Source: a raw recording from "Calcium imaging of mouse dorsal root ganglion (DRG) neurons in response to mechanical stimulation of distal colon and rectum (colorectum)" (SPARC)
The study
The authors remove mouse colorectum with its spinal nerves and T12 to S1 dorsal root ganglia (DRGs), keep them in 32–34°C Krebs solution, stimulate the colorectum mechanically and chemically, and image ganglion neurons to map which respond and where they lie.

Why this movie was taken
It is one of many recordings across ganglia, mice and stimuli; nobody chose it for what it shows. It films the S1 ganglion of a 19.5-week female in the zymosan group (not explained in the record). VGLUT2 sensory neurons express GCaMP6f, brighter when calcium rises. The file name suggests graded distension (15 to 60 mmHg steps); onset times are not recorded. Widefield; 175 frames, one kept in 12 of 2100, over about 35 s (timing inferred from this mouse's other recordings); scale unknown. Top: fluorescence, reduced in size. Bottom: same field, aligned, each spot's rise over baseline relative to its surroundings (black none, white 4%), lightly smoothed. It hides field-wide changes; movement, focus shifts or debris can light it up, and rings or crescents are probably dust. Brief events can be missed. Few neurons in a ganglion serve the colon.

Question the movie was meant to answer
Do any neurons in this ganglion change calcium during the recording, and if so, which, when and for how long?

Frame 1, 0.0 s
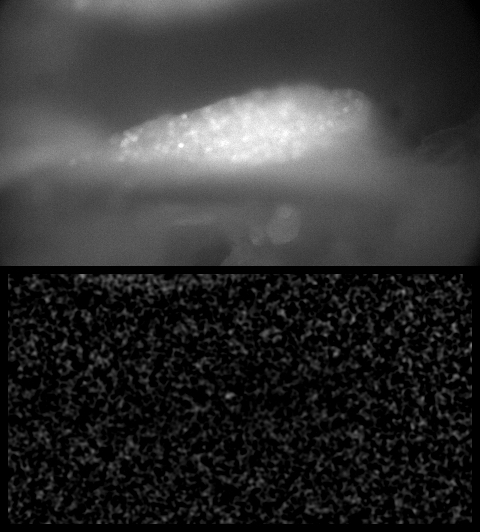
The S1 dorsal root ganglion holds the cell bodies of sacral sensory neurons, each with one axon branch running to the periphery and one to the spinal cord. A small subset reaches the distal colon and rectum through the pelvic nerve. Stretch of the gut wall opens mechanically gated channels in their endings, and spikes that travel up the axon and invade the soma open voltage-gated calcium channels; GCaMP6f reports that calcium entry, usually with a fast rise and a decay over about a second. Graded distension would probably recruit low-threshold afferents first and higher-threshold, putatively nociceptive ones later. Zymosan, in other work, inflames or sensitises colorectal afferents, but its role here is not stated.

At the start the ganglion looks largely quiet. Its tightly packed somata give a steady glow, and a few stand out as bright, especially at the tapered end and along the edge. That resting brightness may reflect higher indicator expression, higher basal calcium, unhealthy cells or simply better focus, so it does not show firing. Relative to baseline, one small spot in the middle of the ganglion is faintly raised above the noise. It could be a neuron with slightly elevated calcium, but one frame cannot separate that from noise or slight movement.

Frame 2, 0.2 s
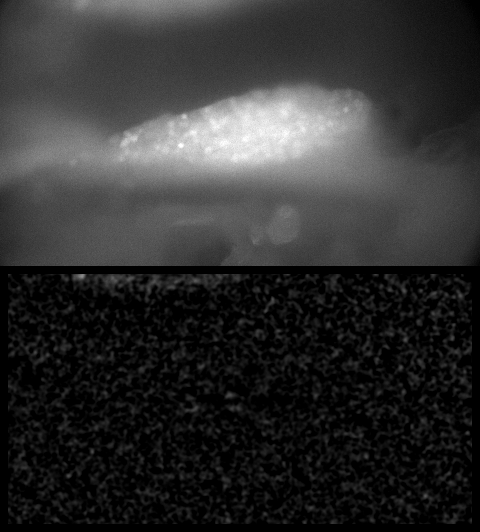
The S1 neurons remain essentially quiet: over this 0.2 s no soma shows a rise that stands clear of the flicker. The faint mid-ganglion spot from the first frame is still there but weaker, now with one or two equally faint patches nearby. A GCaMP6f transient caught near its peak could fade like this, but so could noise or slight tissue movement, so I would not count it as a spike-driven response. The somata that were bright at rest, at the tapered end and along the edge, keep their glow without rising over baseline, which fits differences in expression, basal calcium or focus rather than new firing.

The clearest raised signal lies outside the ganglion, in the blurred tissue at the border of the field, where it was already present in the first frame. It has no neuron-like outline, and the tissue sitting slightly displaced in the bath is the likelier cause. If distension has begun, it has not yet visibly recruited any neuron here.

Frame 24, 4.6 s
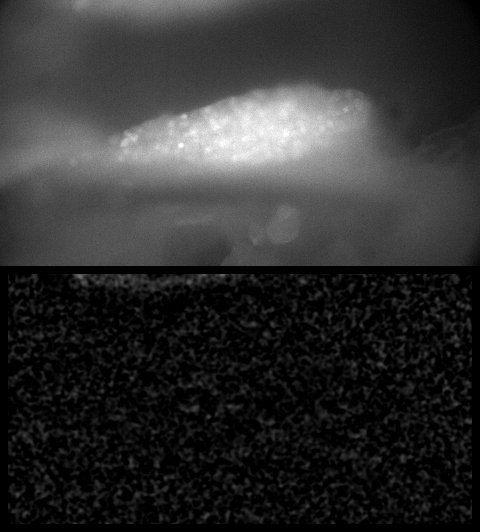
Most S1 neurons stay quiet across these 4.4 s, but one soma in the middle of the ganglion gives a weak, brief rise that may be a small calcium transient. It emerges at about 3.2 s, reaches only around 1% at 3.6 to 3.8 s and is gone by 4.2 s. One spike, or very few, in a deep or weakly expressing neuron could do this, and the border tissue does not change meanwhile, so movement is a weaker explanation. The rise is barely above the noise, so it is a candidate and not yet a response. The spot seen in the first frame, at a different place, has gone. The other faint patches come and go where they were, no stronger than before, which fits noise or small movements over bright, uneven somata.

The brightest resting somata, at the tapered end and along the edge, keep their glow without a rise over baseline. The border tissue stays raised throughout, so it probably reflects a lasting difference in position or focus. Any gut stretch so far has recruited at most this one cell, or afferents in other ganglia, out of focus or below detection.

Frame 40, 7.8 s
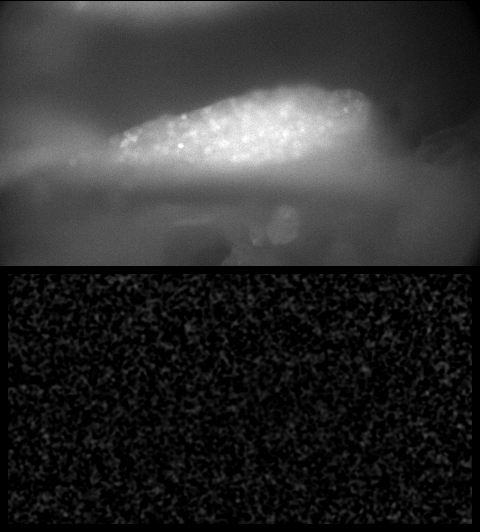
One mid-ganglion soma is now probably giving small, repeated calcium transients. It rises at 4.8 s, peaks near 1.5% at 5.0 s and fades by 5.4 s, then rises again from 6.2 s, peaks near 1.2% at 6.4 s and is gone by about 7 s. Both events sit exactly where the weak rise at 3.6 s was, so three similar events have followed one another at intervals of about 1.4 s. Single GCaMP6f transients follow single spikes in this kind of preparation (PMC6513768), so sparse firing of one afferent fits. The events remain small and the first looks slightly elongated, so they are not beyond doubt, and no neighbour joins in. The border tissue does not change during them, which argues against shared movement.

A spot at the rim of the blunt end, at about 6.0 to 6.4 s, is different: it sits where a sharp brightness edge would turn a tiny displacement into an apparent rise. The preparation itself shifts only later. Between 7.2 and 7.8 s the raised signal in the border tissue disappears, just as an empty strip opens along that border, which supports a mechanical or edge origin for that signal. Distension could tug on the attached nerves, but so could bath flow.

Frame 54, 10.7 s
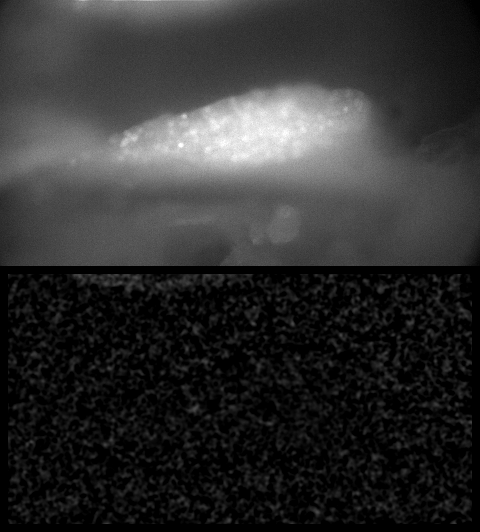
The mid-ganglion soma may give one more, weaker transient: a rise of about 0.8% at 8.5 to 8.7 s, in the same place as before and gone by 9.1 s. It is too faint to count alone, but its position makes sparse firing of the same afferent plausible. No other soma rises and decays. A faint patch in the tapered half, near the brightest resting soma, recurs at about 8.2, 8.9, 9.7 and 10.7 s, barely above noise. Weak ongoing firing could look like this, but so could tiny displacements of a bright, uneven cluster of cells, and nothing separates them yet.

A small spot returns from about 9.1 to 9.7 s just outside the blunt end, where the spot at 6.2 s was. It lies beyond the packed somata, so debris or a shifting edge is likelier than calcium entry, although it recurs in place.

At 10.7 s the border tissue is raised again, just as the empty strip beside it closes. Loss with one shift and return with its reversal strengthens the mechanical or edge explanation. The ganglion is being nudged back and forth, without clear recruitment of any afferent by the movement.

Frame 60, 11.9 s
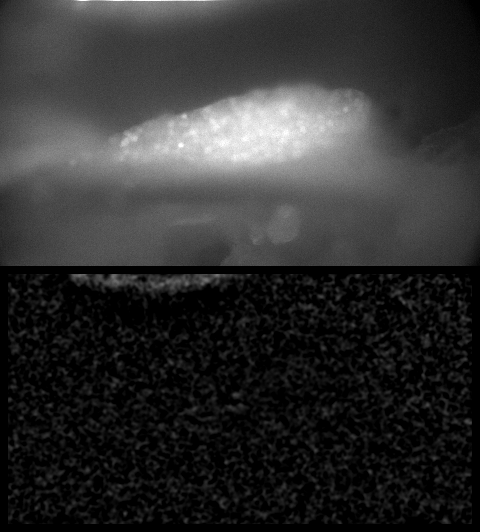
One candidate deserves slightly more weight: the faint patch beside the brightest resting soma in the tapered half stays in place at 10.7, 10.9 and 11.1 s, weakens at 11.3 s and is lost in the flicker by 11.5 s. Lasting through several samples makes random noise less likely than I suggested. A small GCaMP6f transient, from one or a few spikes in a nearby or deeper neuron, could last this long. However, the rise is only around 1%, has no clear soma outline, and lies next to a bright cell whose slight displacement would mimic it, so I would not count it as a response.

The preparation is probably still moving: the border tissue brightens steadily through 11.9 s, as its glaring edge extends further into the field. That gradual change suggests slow drift or tilt, possibly from gut filling, but nothing ties it to distension. Faint streaks mid-ganglion at 11.9 s are no stronger than earlier flicker. No afferent is convincingly recruited.

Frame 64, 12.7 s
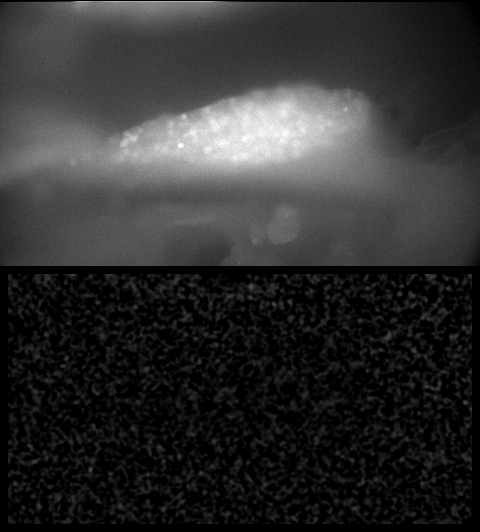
The S1 neurons still give no convincing calcium response. The mid-ganglion spot seen at 11.9 s persists at 12.1 s and is lost by 12.3 s, while the patch beside the brightest resting soma returns weakly at 12.1 and 12.3 s, then sinks into the flicker by 12.5 s. Its repeated return to that place argues against purely random noise, but it stays faint and lacks a soma outline. Tiny shifts of a bright neighbour are still likelier than spikes, although weak, irregular firing in a deeper cell remains possible.

The border tissue stays raised through 12.5 s and loses its signal abruptly by 12.7 s, as its glaring edge recedes and an empty strip reopens. This repeats the earlier loss at 7.8 s, so my suggestion of slow drift or tilt was incomplete: the preparation also shifts back and forth. Bath flow or gut movement could do this, and no afferent is visibly recruited with it.

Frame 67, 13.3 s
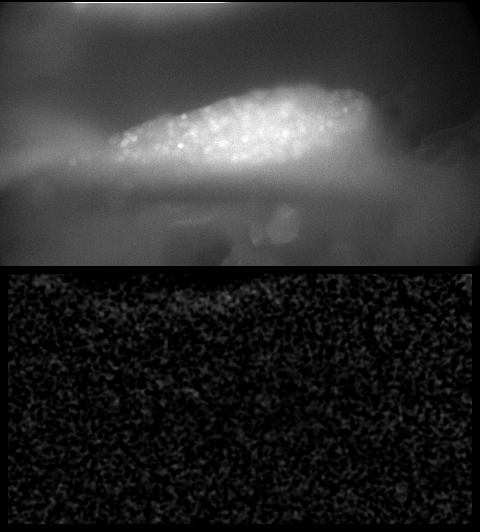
No S1 neuron gives a convincing calcium response, but two faint patches appear in the tapered half as the preparation moves again. One, between the brightest resting soma and the ganglion edge, emerges by 13.1 s and is slightly stronger at 13.3 s; the other, at the tapered tip, is barely above the flicker. A small GCaMP6f transient could build like this over 0.2 s. However, both patches lie among sharply bright somata, have no clear cell outline and rise by only around 1%, so displacement or a focus change remains likelier. Whether they decay in place or follow the movement should help separate these explanations.

The border tissue changes from 12.9 s onward: its margin falls below its surroundings while a flanking band rises, and both grow smoothly to 13.3 s. This paired loss and gain fits moving or defocusing tissue and stray light, not spiking cells. Gut filling could pull on the attached nerves, but nothing here identifies it.

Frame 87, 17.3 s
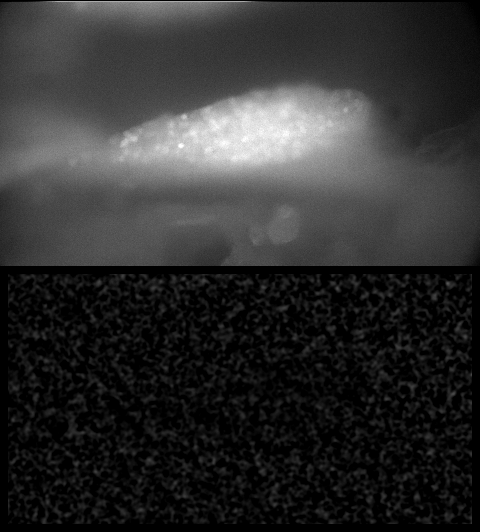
The S1 neurons still give no convincing calcium response over these 4 s. The patch between the brightest resting soma and the ganglion edge lingers to about 13.9 s, sinks into the flicker, returns from about 14.7 s in nearly the same place, becomes a thin crescent with a darker area beside it by 15.9 s, and is gone again by 16.7 s. Fading while the border tissue stays displaced means it does not simply follow that movement, which slightly weakens my earlier explanation. Still, a crescent paired with a dip fits a small local shift of a bright cell better than calcium filling a whole soma. The tapered-tip patch is also lost by 13.9 s.

The border tissue holds its paired loss and gain to about 17.1 s, then comes close to baseline by 17.3 s as its glaring edge extends again. The preparation therefore sat displaced for about 4.4 s after the shift at 12.7 s. Distension steps of 5 s are used in this kind of preparation (PMC6513768), so a held gut stretch tugging on the nerves could explain it, though no pressure record confirms this. If so, it recruited no visible neuron.

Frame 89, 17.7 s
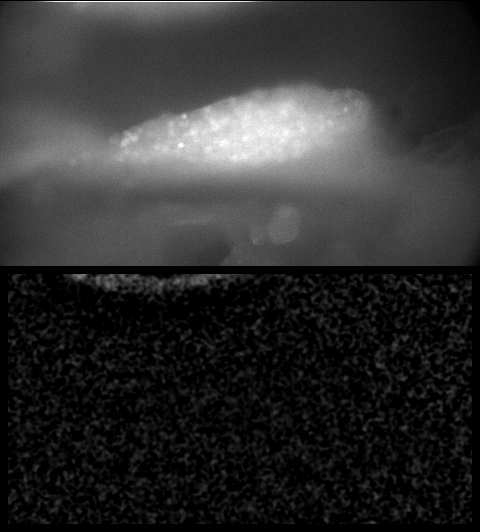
The S1 neurons remain quiet through these 0.4 s. No soma rises above the flicker, and the patch between the brightest resting soma and the ganglion edge does not return, even though the preparation moves again. Movement therefore does not light up that patch every time. Neither displacement nor weak firing is settled as its cause, but nothing here adds to the case for spiking.

The border tissue rises between 17.3 and 17.5 s and holds at 17.7 s, as its glaring edge lengthens and the band beside it darkens relative to its surroundings. My last note treated the near-baseline level at 17.3 s as a return to position, but the tissue was probably passing through it toward the opposite displacement. A broad rise without cell outlines still fits shifting tissue or stray light better than calcium entry. If the gut is pulling on its nerves, that tug has not visibly made any neuron here fire.

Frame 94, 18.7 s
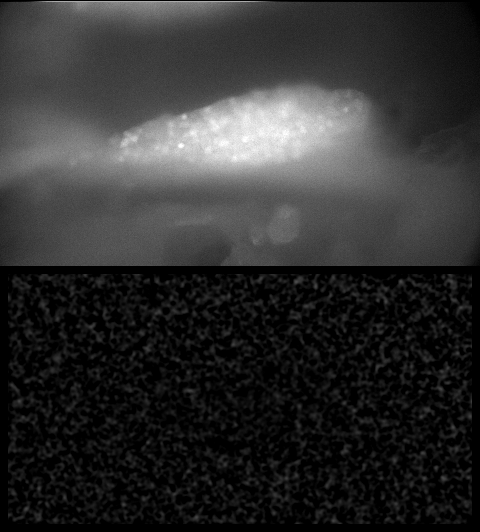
The S1 neurons stay quiet through this second: no soma rises above the flicker and then decays, and the tapered-tip patch does not return. The patch between the brightest resting soma and the ganglion edge is absent until it barely reappears at 18.7 s. Calcium entry from even a short burst of spikes would probably outlast several samples here, so any firing in the visible cells is absent, very sparse or too weak to detect.

The border tissue stays raised through 18.5 s, then loses its signal by 18.7 s as its glaring edge shortens and an empty strip begins to open. This is the third such abrupt loss, after those at 7.8 and 12.7 s, and the last two are 6 s apart. Stepped distension of the gut, with a short release between steps, could produce this, as could bath flow. Slow gut contractions are less likely if the bath contains nifedipine, as in this kind of preparation elsewhere (PMC6513768). Stepwise image alignment may make a smooth drift look sudden. The ganglion again shows no visible recruitment with the movement.

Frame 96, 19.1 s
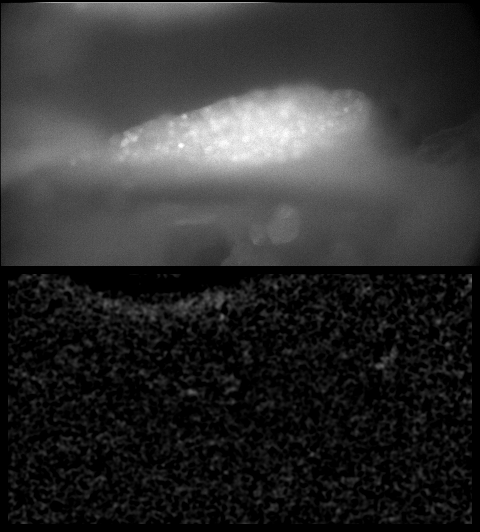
The S1 neurons still give no convincing calcium response, but the patch between the brightest resting soma and the ganglion edge returns as the preparation moves. It is barely above the flicker at 18.7 s and slightly clearer at 18.9 and 19.1 s, still small and without a full soma outline. Another faint patch appears just outside the rim of the blunt end by 18.9 s, where a shifting edge is likelier than a firing cell.

The border tissue again shows a paired loss and gain from 18.9 s, as at 12.9 to 13.3 s when the same patch first emerged. At 17.7 s the tissue was displaced the opposite way and the patch was absent, so that absence counted less against movement than I suggested. Displacement in one direction now looks the likelier cause. A gut contraction that both tugs the nerves and excites an afferent could give the same pairing, but nothing here shows one.

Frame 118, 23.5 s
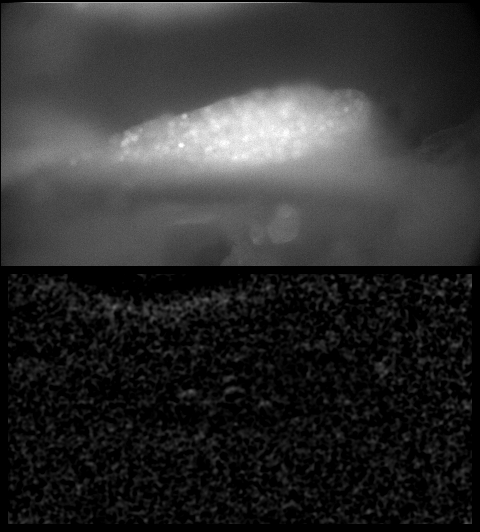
The S1 neurons still give no convincing calcium response. The patch between the brightest resting soma and the ganglion edge now persists weakly for over 4 s, and by 22.1 s a second signal, deeper in the ganglion, has sharpened into two thin, stacked crescents, still present at 23.5 s. A slowly adapting stretch afferent firing steadily could hold its calcium up this long, but it should fill a soma. Crescents at two places, lasting while the border tissue keeps its paired loss and gain, fit slightly displaced bright cells better. The earlier patch did fade during a similar displacement, so the match is incomplete.

The spot just outside the blunt end fades by 19.9 s and is faintly back at 23.5 s, probably debris or a moving edge.

The preparation has stayed displaced since about 18.8 s, for at least 4.6 s. That resembles the hold of about 4.4 s that began at 12.7 s, and the two began about 6 s apart. Two similar holds fit stepped gut distension better than random bath movement, but this remains an inference. Neither hold has clearly recruited a visible neuron. The glaring edge is lengthening again, which may mark the start of a return.

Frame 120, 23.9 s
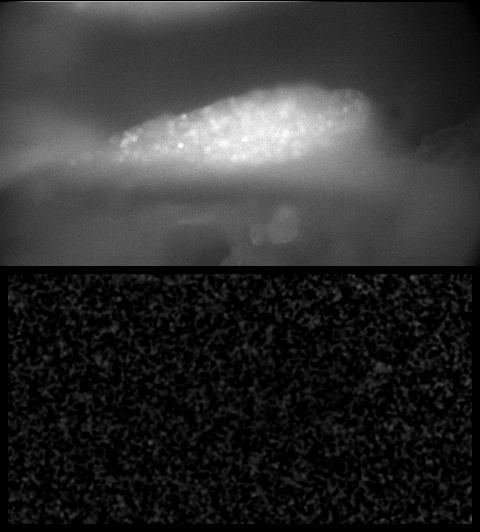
The S1 neurons show no calcium response in this 0.4 s, and the best candidates so far now look mechanical. The patch between the brightest resting soma and the ganglion edge and the stacked crescents deeper in are present at 23.5 s, then both are lost in the flicker by 23.7 s. The border tissue's paired loss and gain collapses in the same step and is gone by 23.9 s, so the preparation probably slid back, as the lengthening edge hinted. Neurons that had been firing for seconds should lose calcium more gradually and need not stop together, which argues against the steadily firing stretch afferent I had left open. Signals this faint could still sink below noise quickly, so weak firing is not fully excluded.

The spot just outside the blunt end behaves differently: it sharpens at 23.7 s and remains, weaker, at 23.9 s. Its position beyond the packed somata still favours debris or a moving edge over a neuron.

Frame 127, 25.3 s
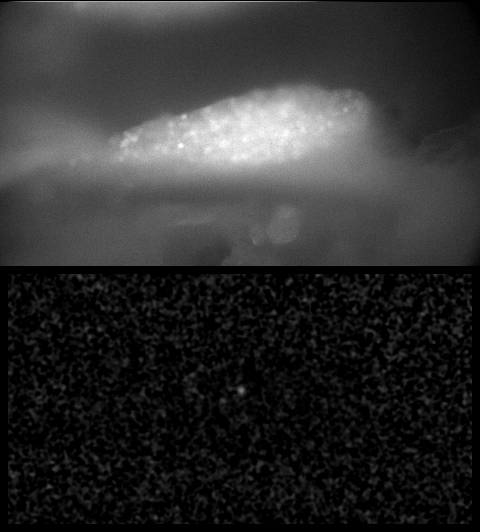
One S1 neuron is probably taking up calcium again. A compact, round spot about the size of a single soma appears mid-ganglion at 25.3 s, clearly above the flicker, from almost nothing at 25.1 s. It lies exactly where the weak rises near 3.6, 5.0 and 6.4 s were, and is already stronger than any of them, so those were probably small transients in the same cell. Spikes invading a soma would raise GCaMP6f this fast and fill the cell, unlike the crescents. The border tissue stays near baseline and no paired dip appears beside the spot, so movement is a weaker explanation here. The rise is only around 2%, but glow from neighbouring cells would dilute a real transient in widefield. Decay in place over a second or so would support firing further. Nothing yet ties it to distension or shows that the cell serves the colon.

The spot just outside the blunt end fades by 24.1 s, returns as a short streak at 24.7 to 25.1 s and sinks again by 25.3 s, still more like debris or a moving edge.

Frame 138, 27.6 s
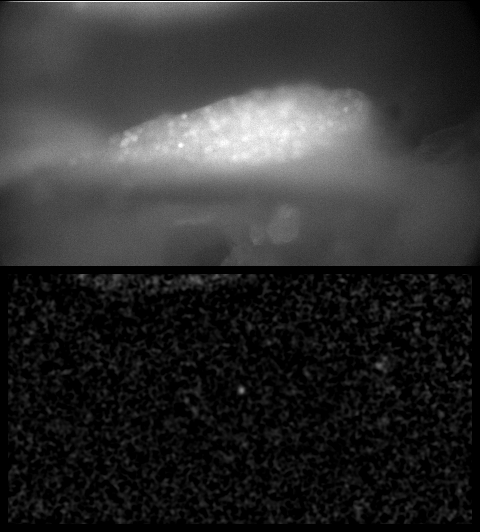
The mid-ganglion neuron very probably fires a train of spikes, the first strong calcium response of the recording. Its spot stays round, soma-sized and fixed in place. It climbs through 25.7 s to its strongest sampled value at 26.1 s, near the top of the 4% scale and more than twice its largest early rise, then declines to just over a third of that by 27.4 s and starts to recover at 27.6 s. A climb over about 0.8 s suggests several spikes, because transients add up in these somata once spikes come faster than about one every 2 s (PMC6513768). The fall fits extrusion and buffering plus GCaMP6f's own decay, and its failure to reach baseline suggests that some spikes continue.

The border tissue stays near baseline during the rise and peak, which argues against movement. It rises again only at about 27.6 s, along with the spot outside the blunt end, so those two are probably mechanical.

No neighbour responds clearly, so activation is sparse. The onset comes about 6 s after the second displaced hold began, the same interval that separated the first two, so a third distension step could have driven this cell. The tissue is not visibly displaced this time, however, and spontaneous firing or a non-colonic afferent remains possible.

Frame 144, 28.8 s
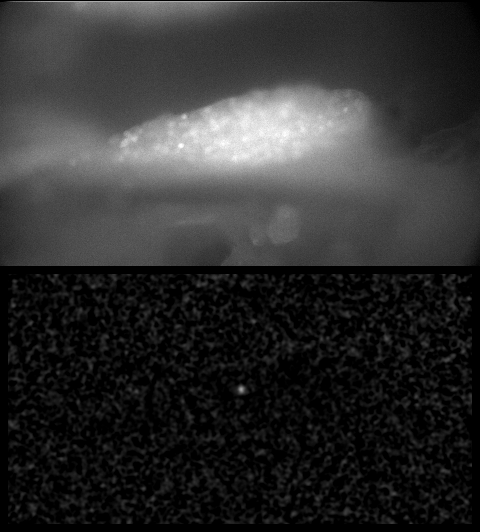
The mid-ganglion neuron probably keeps firing rather than recovering. Its soma brightens again at 27.8 and 28.0 s, dips at 28.2 and 28.4 s, then strengthens through 28.6 to 28.8 s, though it stays below the 26.1 s peak. Calcium has now stayed raised in the same place for about 3.5 s, longer than one GCaMP6f transient should last, so renewed spikes are probably topping it up before it clears. A stretch afferent that adapts slowly to a held distension could fire this way, as could an irregular spontaneous discharge; no recorded stimulus timing separates them.

The first rebound and dip occur while the border tissue stays raised, so they do not simply follow movement. The last rise coincides with that tissue losing its signal by 28.8 s, so displacement or focus could contribute there. The spot outside the blunt end fades by 28.0 s, and no neighbouring soma joins in.

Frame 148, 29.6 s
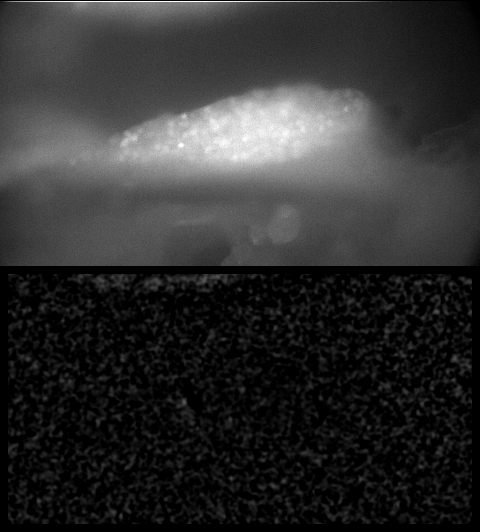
The mid-ganglion neuron probably stops firing, or nearly so, and clears its calcium. Its soma holds close to its 28.8 s level at 29.0 s, weakens at 29.2 s, is faint by 29.4 s and barely above the flicker at 29.6 s. A fall over about 0.6 s fits extrusion, buffering and GCaMP6f's own decay without new spikes to top it up. The fall has begun by 29.2 s, before the border tissue rises at 29.4 s, so that movement does not easily explain it, though small displacement could hasten the final fade. Calcium was therefore raised for about 4 s, with at least one rebound, probably from repeated spiking. Whether a stretch ended, the afferent adapted or a spontaneous bout finished cannot be told.

Beside the brightest resting soma, a small patch sharpens from 29.2 s next to a dark band. That paired gain and loss, like earlier signals there, fits a displaced bright cell better than a second neuron firing.

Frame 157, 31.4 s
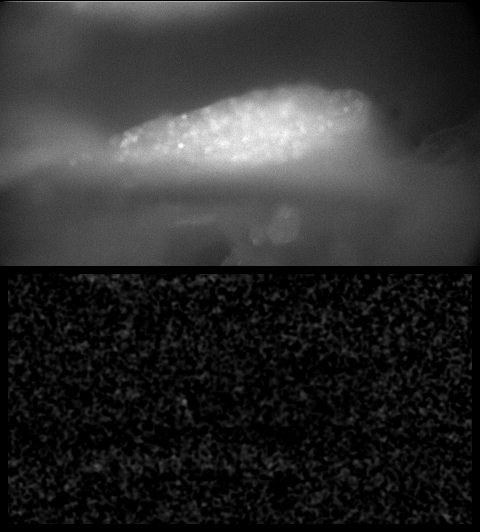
The mid-ganglion neuron very probably fires again, briefly. Its soma is only a faint remnant at 29.8 s, then stands out at 30.2 s as a compact, round spot in the same place, rising around 2%. It is weaker at 30.6 s and lost in the flicker by 30.8 s. A fast rise and a fall within about 0.6 s fit one spike or a short burst, unlike the earlier 4 s of sustained calcium. My last note described the end of a bout, but this was a pause. The discharge is therefore not steady; an afferent firing a few late spikes after a stretch, or discharging irregularly, could do this.

The patch beside the brightest resting soma sharpens at 30.2 s too, so the preparation may have moved then. That patch keeps its crescent and paired dark band at 31.0 s, when the neuron is dark, so movement alone does not explain the neuron's signal. At 31.4 s the whole field dims by 2 to 3%, ganglion and surrounding tissue alike, as a faint, diffuse rise crosses the tissue outside the ganglion. A fall in illumination is likelier than a shared calcium change, because the dimming extends to tissue outside the ganglion. No other neuron responds.

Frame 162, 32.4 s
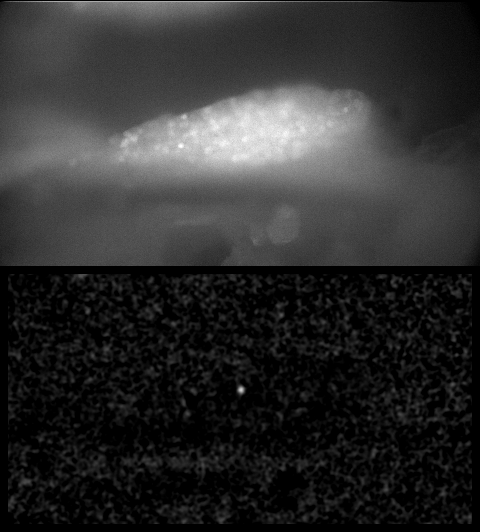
The mid-ganglion neuron very probably starts a second sustained bout of firing. Its soma is dark at 31.4 s, barely emerges at 31.6 s, is clear by 31.8 s and keeps gaining through 32.0 and 32.2 s to a compact, round spot at 32.4 s, about two-thirds as strong as its 26.1 s peak. A climb over about 0.8 s resembles the first bout and suggests repeated spikes, with calcium entering faster than the cell clears it.

Movement explains this poorly: the border tissue rises and then fades by 32.4 s, and the patch beside the brightest resting soma is strongest at 31.6 s and then weakens, while the neuron keeps brightening. The whole field stays dimmed with some flicker, but the neuron brightens relative to its neighbours, so that does not explain it either. This bout begins about 6 s after the first one, matching the 6 s between the two displaced holds at 12.7 and 18.7 s. A regular series of distension steps, with this cell answering only the later ones, could explain that, although spontaneous bursting is not excluded. No sustained decay is visible yet, and no neighbour responds, so activation remains confined to this one cell.

